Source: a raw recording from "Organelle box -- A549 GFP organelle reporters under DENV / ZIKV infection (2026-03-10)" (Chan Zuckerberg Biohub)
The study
Live A549 human lung adenocarcinoma cells, each well carrying one GFP-tagged organelle marker, were imaged in 3D every 6 h on a spinning-disk confocal in two uninfected wells, a Dengue-virus well and a Zika-virus well. The collection allows organelles to be compared with and without infection.

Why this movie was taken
It is one uninfected control field (well A1) among 32 control fields for this marker, not chosen for what it shows. Left: GFP-tagged NPM1, a nucleolus marker, as the archive's maximum projection, which may not span the cells' whole depth. Right: label-free phase, one plane, reconstructed from brightfield. Scale 0.353 µm per pixel. There are four frames, at 0, 6, 12 and 18 h after the first; no virus was added to this well. Cells can move, divide or detach unseen between frames. GFP is reduced in size and shown with gamma 0.7 and fixed contrast; the brightest parts can saturate. Bleaching, drift and focus were not corrected. Fields of one well may overlap and are not independent replicates.

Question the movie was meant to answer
In uninfected cells, what do the distribution and brightness of NPM1, and the cells' number and shape, look like over 18 h, as a baseline for the infected wells?

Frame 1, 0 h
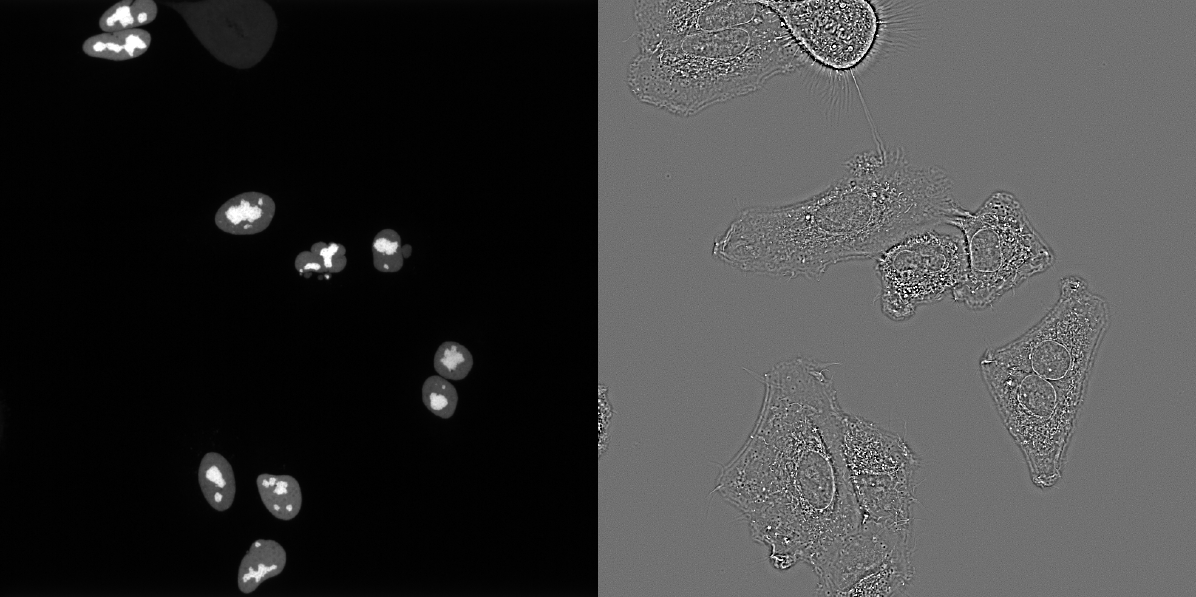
NPM1 is an abundant, multivalent phosphoprotein that condenses with ribosomal RNA and proteins to form the nucleolus's outer granular component, where ribosomal subunits mature; it also exchanges with a dilute nucleoplasmic pool. Its distribution therefore reports nucleolar organisation, and this uninfected well sets the baseline against which dengue or Zika effects can be judged.

Most of these sparse, spread A549 cells are in interphase with assembled nucleoli: NPM1 fills one to several large, irregular bodies per nucleus, over a dimmer nucleoplasm. Such lobed nucleoli are typical of proliferating cancer cells with active ribosome production, though activity is not measured here.

The rounded cell at the top edge, anchored by retraction fibres, is probably in mitosis. Its NPM1 is faint and spread through the whole cell body, as expected once the nuclear envelope opens and nucleoli disassemble. A narrow NPM1-poor streak about 9 µm long crosses its middle and may be condensed chromosomes seen edge-on as a metaphase plate, though no chromosome marker confirms this.

Even without virus, some nuclei are abnormal. One cell has a multilobed nucleus with several small satellite bodies, some rich in NPM1, and its neighbour has a lobed nucleus with a small NPM1-dim satellite. These look like micronuclei, probably left by earlier chromosome missegregation, although a satellite touching its nucleus could be a bleb. To the right, two nuclei of equal area (about 133 µm² each) and NPM1 content press together within one apparent outline. They could be abutting sister cells whose boundary is not resolved, or one binucleate cell after failed cytokinesis.

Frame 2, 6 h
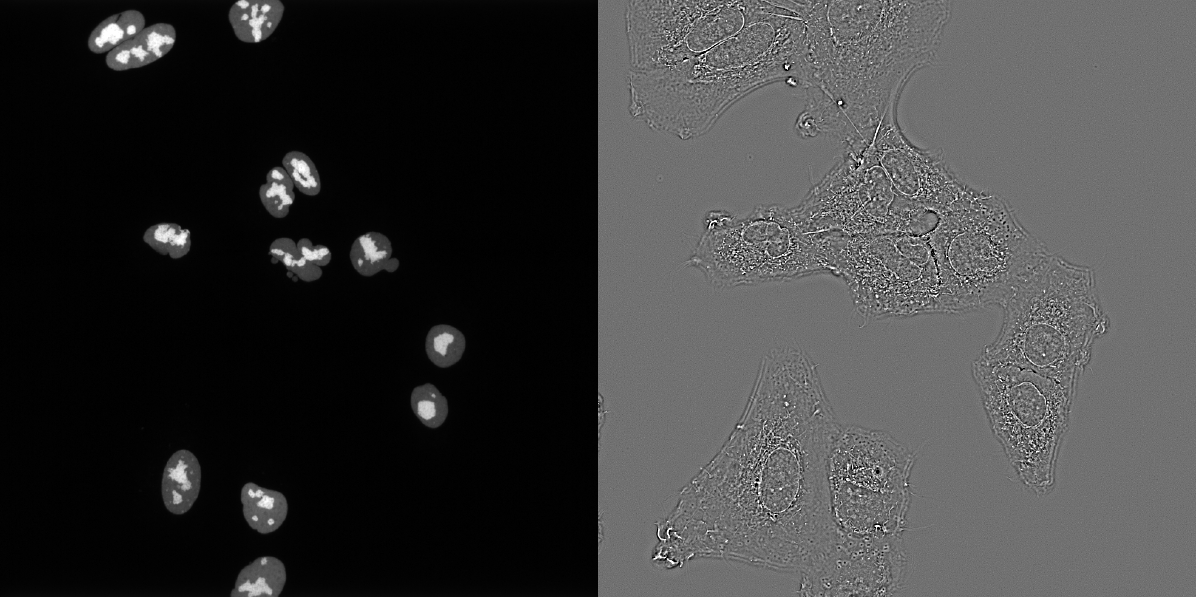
The rounded cell at the top edge has probably completed mitosis: no rounded cell remains there, and a flat, well-spread cell lies in its place, its nucleus enclosing several separate NPM1 bodies. If this is a daughter, NPM1 has recondensed around reactivated rDNA. The identity is inferred, because this nucleus is already large (at least 229 µm²) and several other interphase nuclei also hold separate bodies, so these alone do not prove early G1.

Visible nuclei, counting the mitotic cell as one, rise from 11 to 13. Three smaller nuclei of about 135–150 µm², with nearly equal NPM1 content, now occupy the area around the former large elongated cell, whose nucleus measured about 235 µm². It too probably divided, and the third may be the mitotic cell's other daughter, although it is much smaller than the top-edge nucleus. Unseen movement leaves lineage unresolved.

The multilobed nucleus and its neighbour have each enlarged by about 30% as their cells spread, so their defects are compatible with survival. The small satellites now visible are NPM1-dim, and the neighbour's still touches its nucleus, so a bleb remains possible.

The right-hand pair of nuclei has moved apart, and a boundary-like line now lies between them. This favours two abutting cells, perhaps sisters, over a binucleate cell.

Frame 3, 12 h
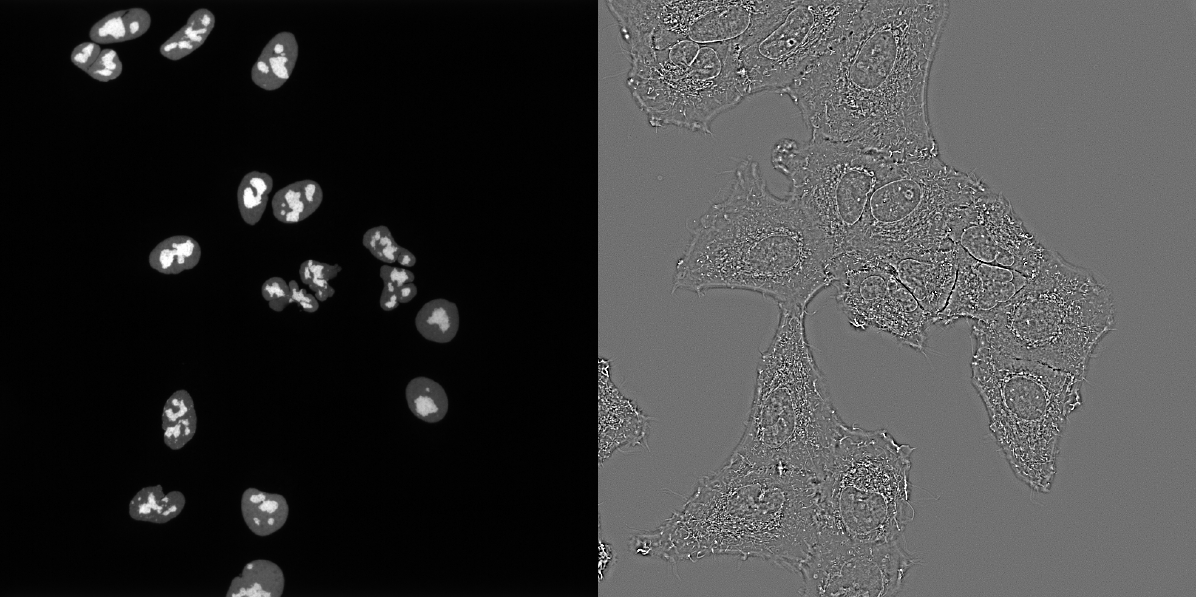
Cells kept proliferating over this interval: separate nuclei, counting each lobed cluster by cell outline, rise from 13 to about 17. The multilobed cell and its lobed neighbour have probably both divided. In their place lie four smaller, abutting cells with phase boundaries between them, each holding a misshapen nucleus or a cluster of nuclear lobes of about 110–140 µm², against 205 and 171 µm² before. Earlier evidence showed only that such cells survive; now it appears they also divide and pass the defect on, probably through renewed missegregation, as micronuclear chromosomes do at the next mitosis in PtK1 cells [PMC6505630]. Apoptotic fragmentation fits less well, because the cells stay flat and attached and NPM1 remains condensed in nucleoli. Several small lobes hold their own NPM1 bodies, so they may carry rDNA.

The large flat cell near the bottom divided too, in all likelihood: two cells now occupy its place, with nuclei of about 180–190 µm², and a compact phase-dense spot between them looks like a midbody, the remnant of cytokinesis. Their NPM1 lies in several ragged pieces, as suits G1.

In the upper-left group, one nucleus is still recognisable by its large and small NPM1 bodies, while its partner is replaced by an elongated and a bilobed nucleus of similar area and NPM1 content. Division is therefore likelier than migration.

By contrast, the two right-hand nuclei enlarge and keep one main nucleolus each, consistent with interphase growth.

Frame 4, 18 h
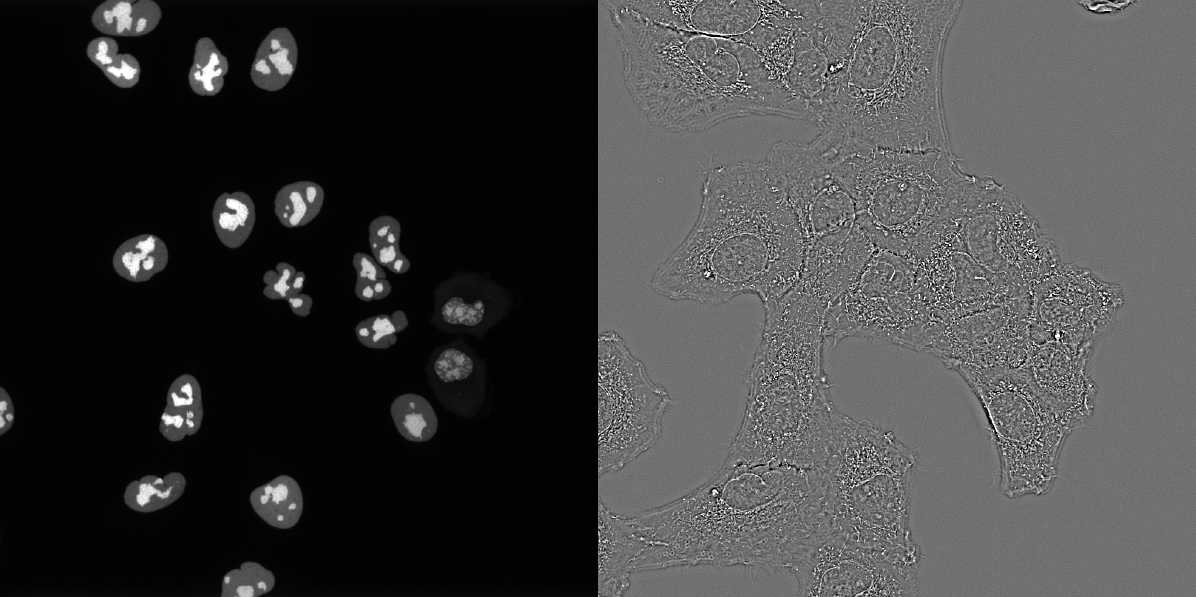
The upper of the two right-hand cells divided, and its presumed daughters are caught rebuilding nucleoli. Two adjacent cells take its place, each with a small nucleus of about 105–110 µm², down from about 167 µm² in the mother, packed with fine NPM1 foci, and with a faint NPM1 haze through the cytoplasm. A compact phase-dense spot between them looks like a midbody, so cytokinesis is ending. This fits telophase to very early G1: NPM1 released at mitosis is still being imported and is probably in prenucleolar bodies, which in other cells assemble on the chromosome periphery as an early step in nucleolar rebuilding [PMC4032110]. Haze alone could also come from a leaking nuclear envelope, but the paired small nuclei and midbody favour division. The cell below kept its single main nucleolus and did not divide.

The four misshapen cells appear to persist without dividing again. Their nuclear lobes round up and expand, and their ragged NPM1 pieces become rounder and better separated, though not fewer overall. Rounding is expected of liquid-like nucleoli, whose shape relaxes over hours in other human cells [PMC6879204]; merging is not shown here. In the lower of the bottom pair, NPM1 goes from about three pieces to two, so fusion is possible there.

Visible nuclei rise from about 17 to 19: one by this division, and one at the left edge as a cell already partly in view moves further into the field. The small abutting lobes at upper left now look clearly like one bilobed nucleus.

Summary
NPM1 condenses around ribosome-building sites as the nucleolus's granular component, disperses at mitosis and recondenses in daughters. At every time point, interphase A549 cells kept bright, irregular NPM1 bodies over a dimmer nucleoplasm. At 0 h a rounded, probably mitotic cell held faint, diffuse NPM1 crossed by an NPM1-poor streak that may be its chromosomes; by 6 h a flat cell, perhaps a daughter, lay there. The large elongated cell had probably also divided by 6 h, although lineage is uncertain. By 12 h two cells with abnormal nuclei appeared replaced by four, each with lobed or fragmented nuclei; one bottom cell had become two with a midbody-like spot between them, and one upper-left cell had probably divided. At 18 h the upper right-hand cell's presumed daughters, also joined by a midbody-like spot, carried fine NPM1 foci and a cytoplasmic haze, the clearest view of nucleolar reassembly. Meanwhile nucleolar pieces in the four misshapen cells became rounder and smoother but not fewer. Visible nuclei, counting each lobed cluster by cell outline, numbered 11, 13, about 17 and 19, mostly through inferred divisions, with some movement across the field edge.

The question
Largely answered for this field. All four frames show the baseline distribution: one to several nuclear NPM1 bodies, interrupted by diffuse signal at 0 h and by fine foci with cytoplasmic haze at 18 h, both attributable to division. Nuclei rise from 11 to 19, and cells stay flat and become more crowded, with no clear death, though detachment could go unseen. Nuclear shape is not uniformly normal: lobed nuclei occur without virus, here and in another uninfected well. Brightness is partly answered: only about a fifth of nucleolar area is clipped at 0 h and 5–10% later. The typical interphase nucleus shows nucleolar and nucleoplasmic signal about a tenth lower by 18 h, which nuclear growth, changing cell mix, bleaching or focus could explain; the projection may miss depth. This one field, with 6 h gaps and no infected comparison, cannot establish well-level variation or viral effects.

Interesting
1. Nuclear defects probably pass through division. Two adjacent cells with lobed nuclei seem to yield four misshapen ones by 12 h, all apparently still present at 18 h. This could reflect recurrent chromosome missegregation or a defective lamina. Moderately sure, because the divisions were unseen. Image every 5–10 min with H2B and lamin markers, and score micronuclei and centromeres.

2. The right-hand pair keeps one main nucleolus each and starts with the least NPM1 per nucleus in the field; the upper cell later divides and the lower does not. In the lower cell, nuclear area grows about 45% over 18 h while nucleolar intensity falls about 30% and total NPM1 signal does not fall. Dilution or spreading during nuclear growth therefore fits better than loss of NPM1, and low tag expression could explain the low start. Moderate confidence; focus may contribute. Measure 3D intensity alongside nascent rRNA labelling and a cell-cycle reporter.

3. A central nucleus has a ring-like nucleolus at 6 h, and one there is crescent-shaped at 12 and 18 h, perhaps the same cell. NPM1 may surround an NPM1-poor cavity, or the body may simply be folded. Low confidence. Examine full z-stacks with fibrillarin and rDNA labels, tracking continuously.

